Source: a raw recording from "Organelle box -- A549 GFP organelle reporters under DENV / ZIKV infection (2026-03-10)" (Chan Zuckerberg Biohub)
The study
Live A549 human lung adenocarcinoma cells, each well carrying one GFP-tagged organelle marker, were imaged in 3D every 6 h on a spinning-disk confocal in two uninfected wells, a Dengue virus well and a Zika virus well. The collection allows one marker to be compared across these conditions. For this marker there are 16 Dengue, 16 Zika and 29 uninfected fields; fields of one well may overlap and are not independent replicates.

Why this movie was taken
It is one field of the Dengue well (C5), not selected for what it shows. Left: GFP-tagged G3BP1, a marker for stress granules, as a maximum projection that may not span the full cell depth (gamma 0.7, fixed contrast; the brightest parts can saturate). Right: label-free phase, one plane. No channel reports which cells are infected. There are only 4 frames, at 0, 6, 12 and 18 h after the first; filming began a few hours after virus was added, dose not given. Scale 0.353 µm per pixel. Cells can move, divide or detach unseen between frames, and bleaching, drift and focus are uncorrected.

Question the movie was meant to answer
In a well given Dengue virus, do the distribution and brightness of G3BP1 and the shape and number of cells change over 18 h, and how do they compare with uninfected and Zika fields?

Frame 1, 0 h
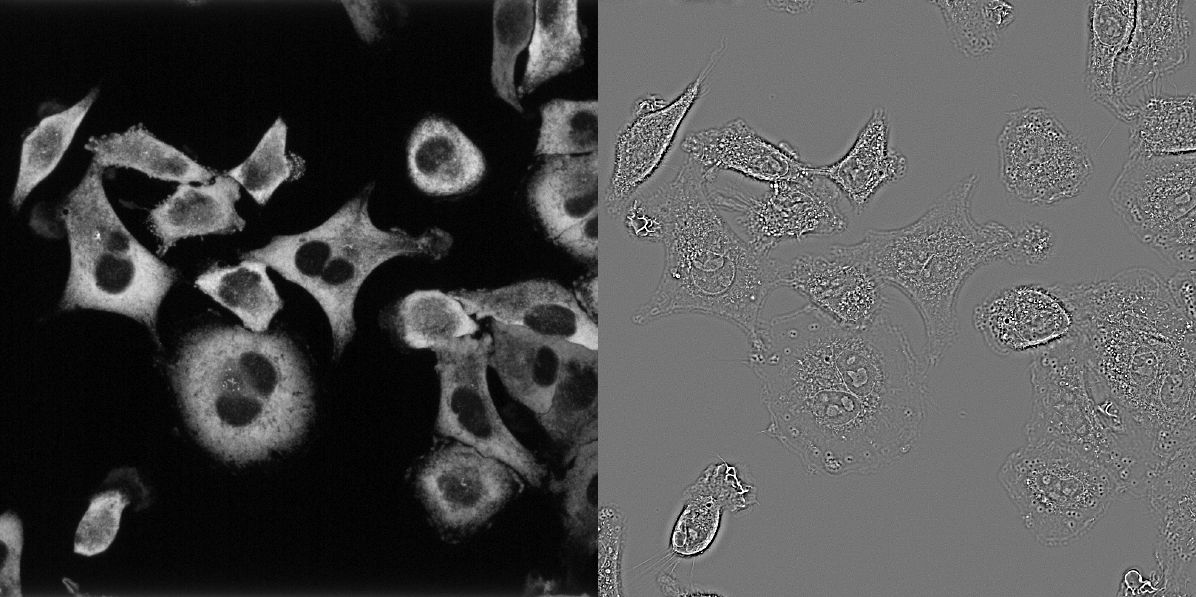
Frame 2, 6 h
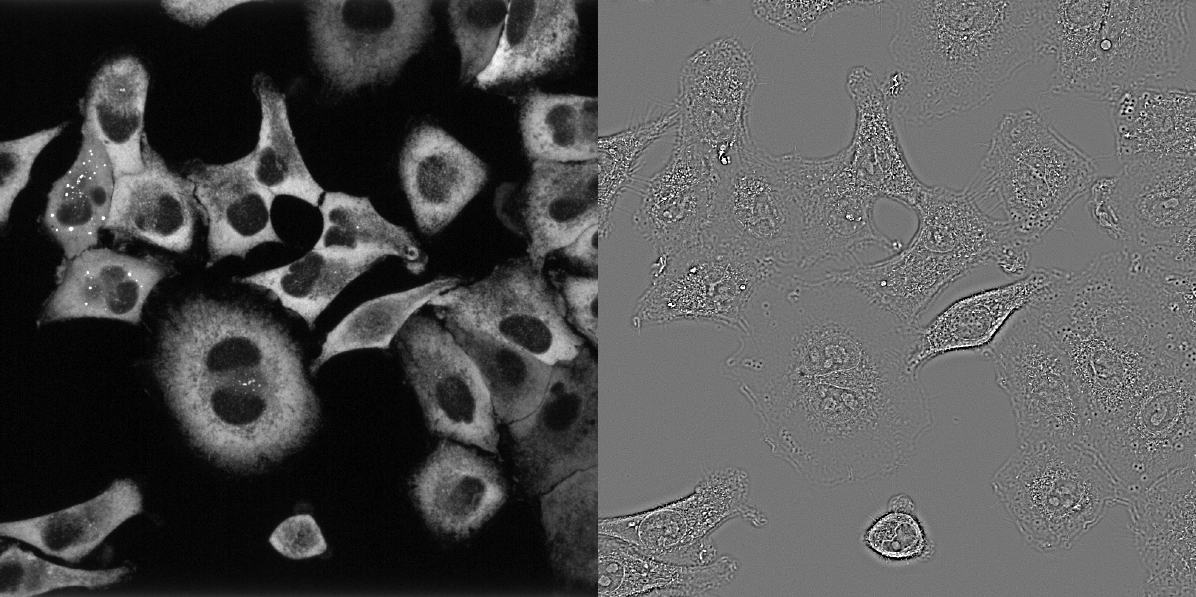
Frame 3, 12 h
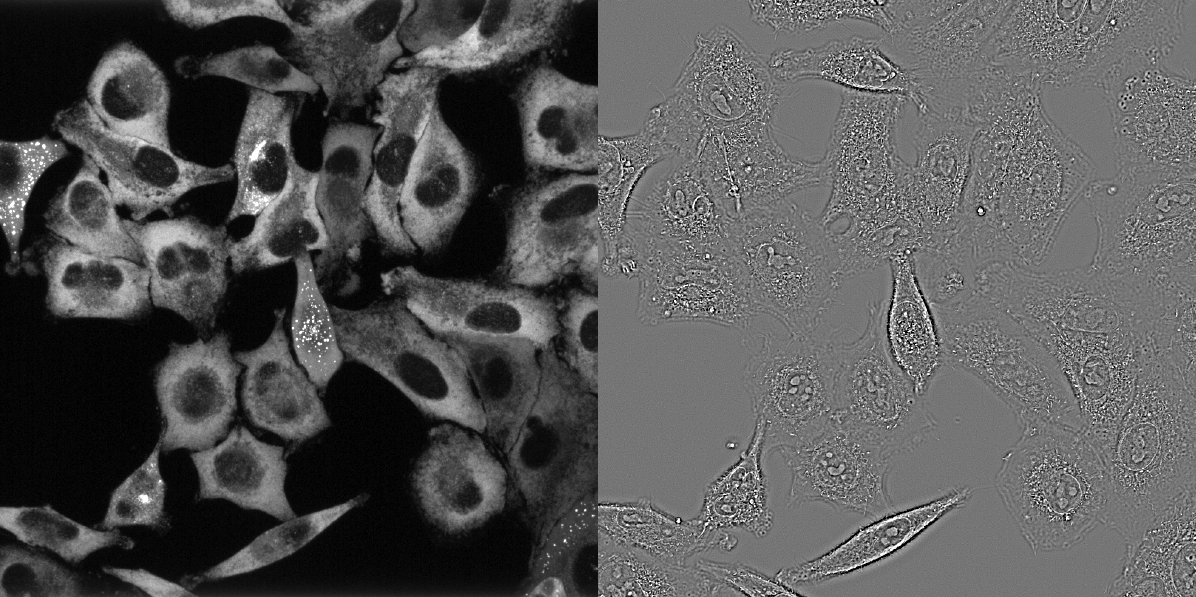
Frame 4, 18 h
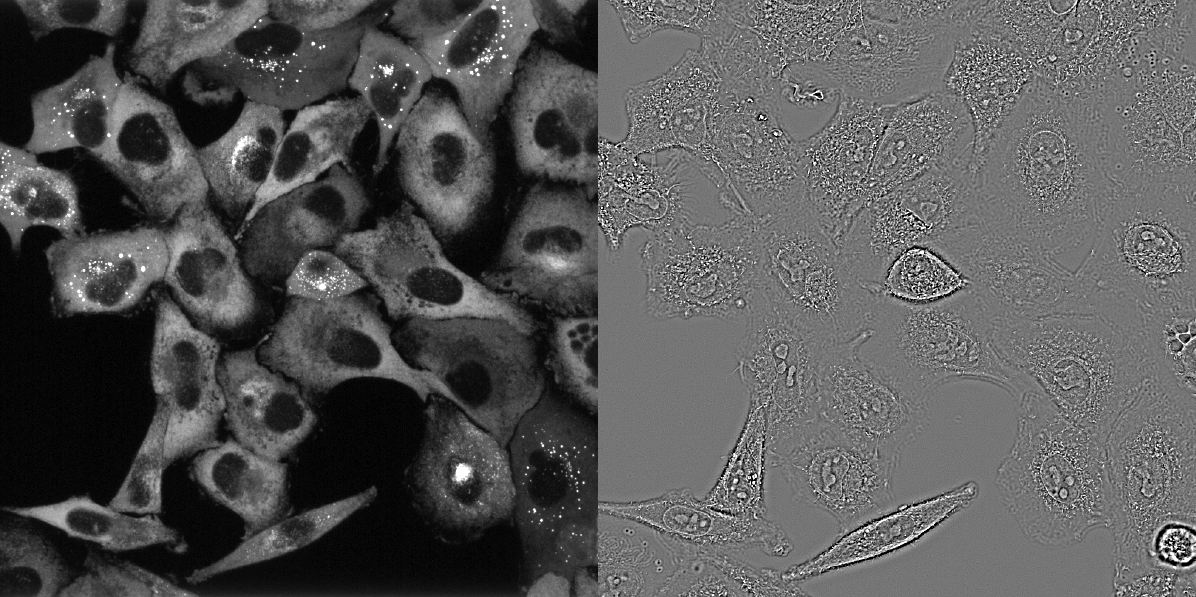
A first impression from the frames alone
One cell may lose its G3BP1 foci and form them again on a 6-12 h scale. Frames: a cell with foci at 6 h, a diffuse cell at 12 h and a cell with foci at 18 h lie in almost the same place. All three share a block-like outline and a lobed or paired nucleus, so they may well be one cell. Its 18 h foci look larger and more clustered beside the nucleus than those at 6 h. Knowledge: stress granules can dissolve when translation recovers through eIF2α dephosphorylation, and oscillating granules have been reported for some RNA virus infections. Inference: repeated PKR activation and GADD34-type feedback could produce such cycles. Stepwise neighbour exchange between 6 h frames is the main alternative. If it is one cell, a snapshot count of foci-positive cells underestimates how many cells have responded.

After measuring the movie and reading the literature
Stress granules may vanish and return in cell
In a well given dengue virus, one cell position shows stress-granule dots at 6 h, none at 12 h and more at 18 h, perhaps a single cell switching them off and on as an earlier study is cited as seeing in dengue-infected liver cells, but snapshots 6 h apart cannot prove it is the same cell.

Stress granules are droplets of stalled messenger RNA marked by G3BP1. Did one cell in a dengue well lose and regain them? The deciding test, continuous identity, cannot be run: frames are 6 h apart, with no nuclear marker or stack. The claim rests on one position in one movie.

The sequence is seen. Bright foci number 4 at 6 h, 0 at 12 h and 17 at 18 h, and the 12 h peak equals that of foci-free neighbours. A nearby cell shows 30 foci at 12 h, so the frame is not blind. But the 6 h foci are few: pasted into the 12 h cell they are only partly recovered, and a 1.5 px blur hides them. The projection may not span the cell, so it could have produced the 12 h absence. Display scaling is fixed and does not explain it.

Identity is inference. Hand outlines overlap by 0.74 from 6 to 12 h, or 0.62 with automatic segmentation, against a chance median of 0.32 and 99th percentile of 0.63. That favours one cell. Against it, nuclear shape changes, and most cells in this field do not hold their place: the median best overlap over the same interval is 0.32. Local exchange can also imitate overlap better than random placement. GFP content does not discriminate.

Losing foci is uncommon: 19 of 21 hand-paired foci cells kept bright foci or a cluster from 12 to 18 h (13 of 15 dengue, 6 of 6 Zika). This lowers the prior. The one better-tracked loss is in DENV_3, where a cell followed by position and nucleoli has 6 objects at 12 h and 2 at 18 h. It shows loss, not return. No second full cycle was found in five other movies. The single uninfected movie shows no multi-focus cells; wells are not replicated, so virus dependence is an association.

I give one-cell off-on 0.5, exchange 0.35, hidden foci 0.15. Mechanism is untested: no infection, PKR, eIF2α or GADD34 readout. Bystander granules or RNase L bodies could look alike.

The idea is not new. The nearest paper opened cites sporadically oscillating granules in dengue-infected Huh7 cells; that original could not be opened. A review describes GADD34-linked oscillation in hepatitis C. What would remain new is one possible A549 example. The record reports no such dynamics.

Snapshot counts may miss past responders, as the DENV_3 cell suggests, but persistence in 19 of 21 means the shortfall from this cause is probably small over 6 h.

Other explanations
(1) Neighbour exchange, about 0.35. For: the field rearranges, nuclear shape changes, persistence is usual (19 of 21). Against: overlap 0.62-0.74 against chance median 0.32; a foci-free cell already sat at the left edge at 6 h, so the foci cell seen there at 12 h need not be this one. (2) Small foci still present at 12 h but outside the projected depth or blurred, about 0.15. For: blur of 1.5 px hides them and the projection may not span the cell. Against: sharp foci in nearby cells of the same frame. (3) Within the one-cell reading, two unrelated responses, such as bystander paracrine granules or RNase L bodies and then stress granules, instead of a feedback cycle: not separable with one marker. (4) Noise for the 6 h and 18 h foci: unlikely, peaks 122 and 134 against at most 55 in foci-free cells.

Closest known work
Nearest opened: PMC5225315 states that the authors' earlier work (Ruggieri et al. 2012) found dengue infection of Huh7 cells induced few sporadically oscillating stress granules, though they detected none in dengue-infected Huh7 cells there. Same: virus, on-off granules. Differs: Huh7, not A549. Left as new: at most one possible A549 example. PMC3873964 (Ruggieri 2012): attempted, not in the open collection. PMC4996823 (opened): review describing assembly/disassembly and GADD34 in HCV-infected, interferon-treated Huh7 cells. PMC10653888 (opened): A549 with DENV4 or Zika, PKR-dependent eIF2α phosphorylation after 12 h, peaking at 24 h; passages read show no granule tracking. PMC13497286 (opened): live G3BP1 in MHV and SFV, granules form then dissolve, no re-formation for SFV. PMC8976915 (opened): bystander G3BP1 granules that vanish within 20 min of stress removal. PMC7008361 (opened): RNase L shrinks stress granules to small bodies. PMC8857493 (abstract only): flavivirus uses VCP-NPL4 to disassemble granules.

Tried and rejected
Threshold 20 foci count: reads texture. Summed GFP as identity test: neighbours too similar. Phase-image registration: implausible shifts, discarded. Automatic segmentation is rough (56 regions at 12 h) and not checked cell by cell, so it serves only as a chance scale. Division of the 0 h cell into the two 6 h foci cells: GFP 2929 against 3282, suggestive only. A second foci cell at 6 h also seems replaced by a foci-free one (overlap 0.50), below the 95th chance percentile (0.54), so not counted. Zika_1 lower-right cell: not trackable from 6 to 12 h.

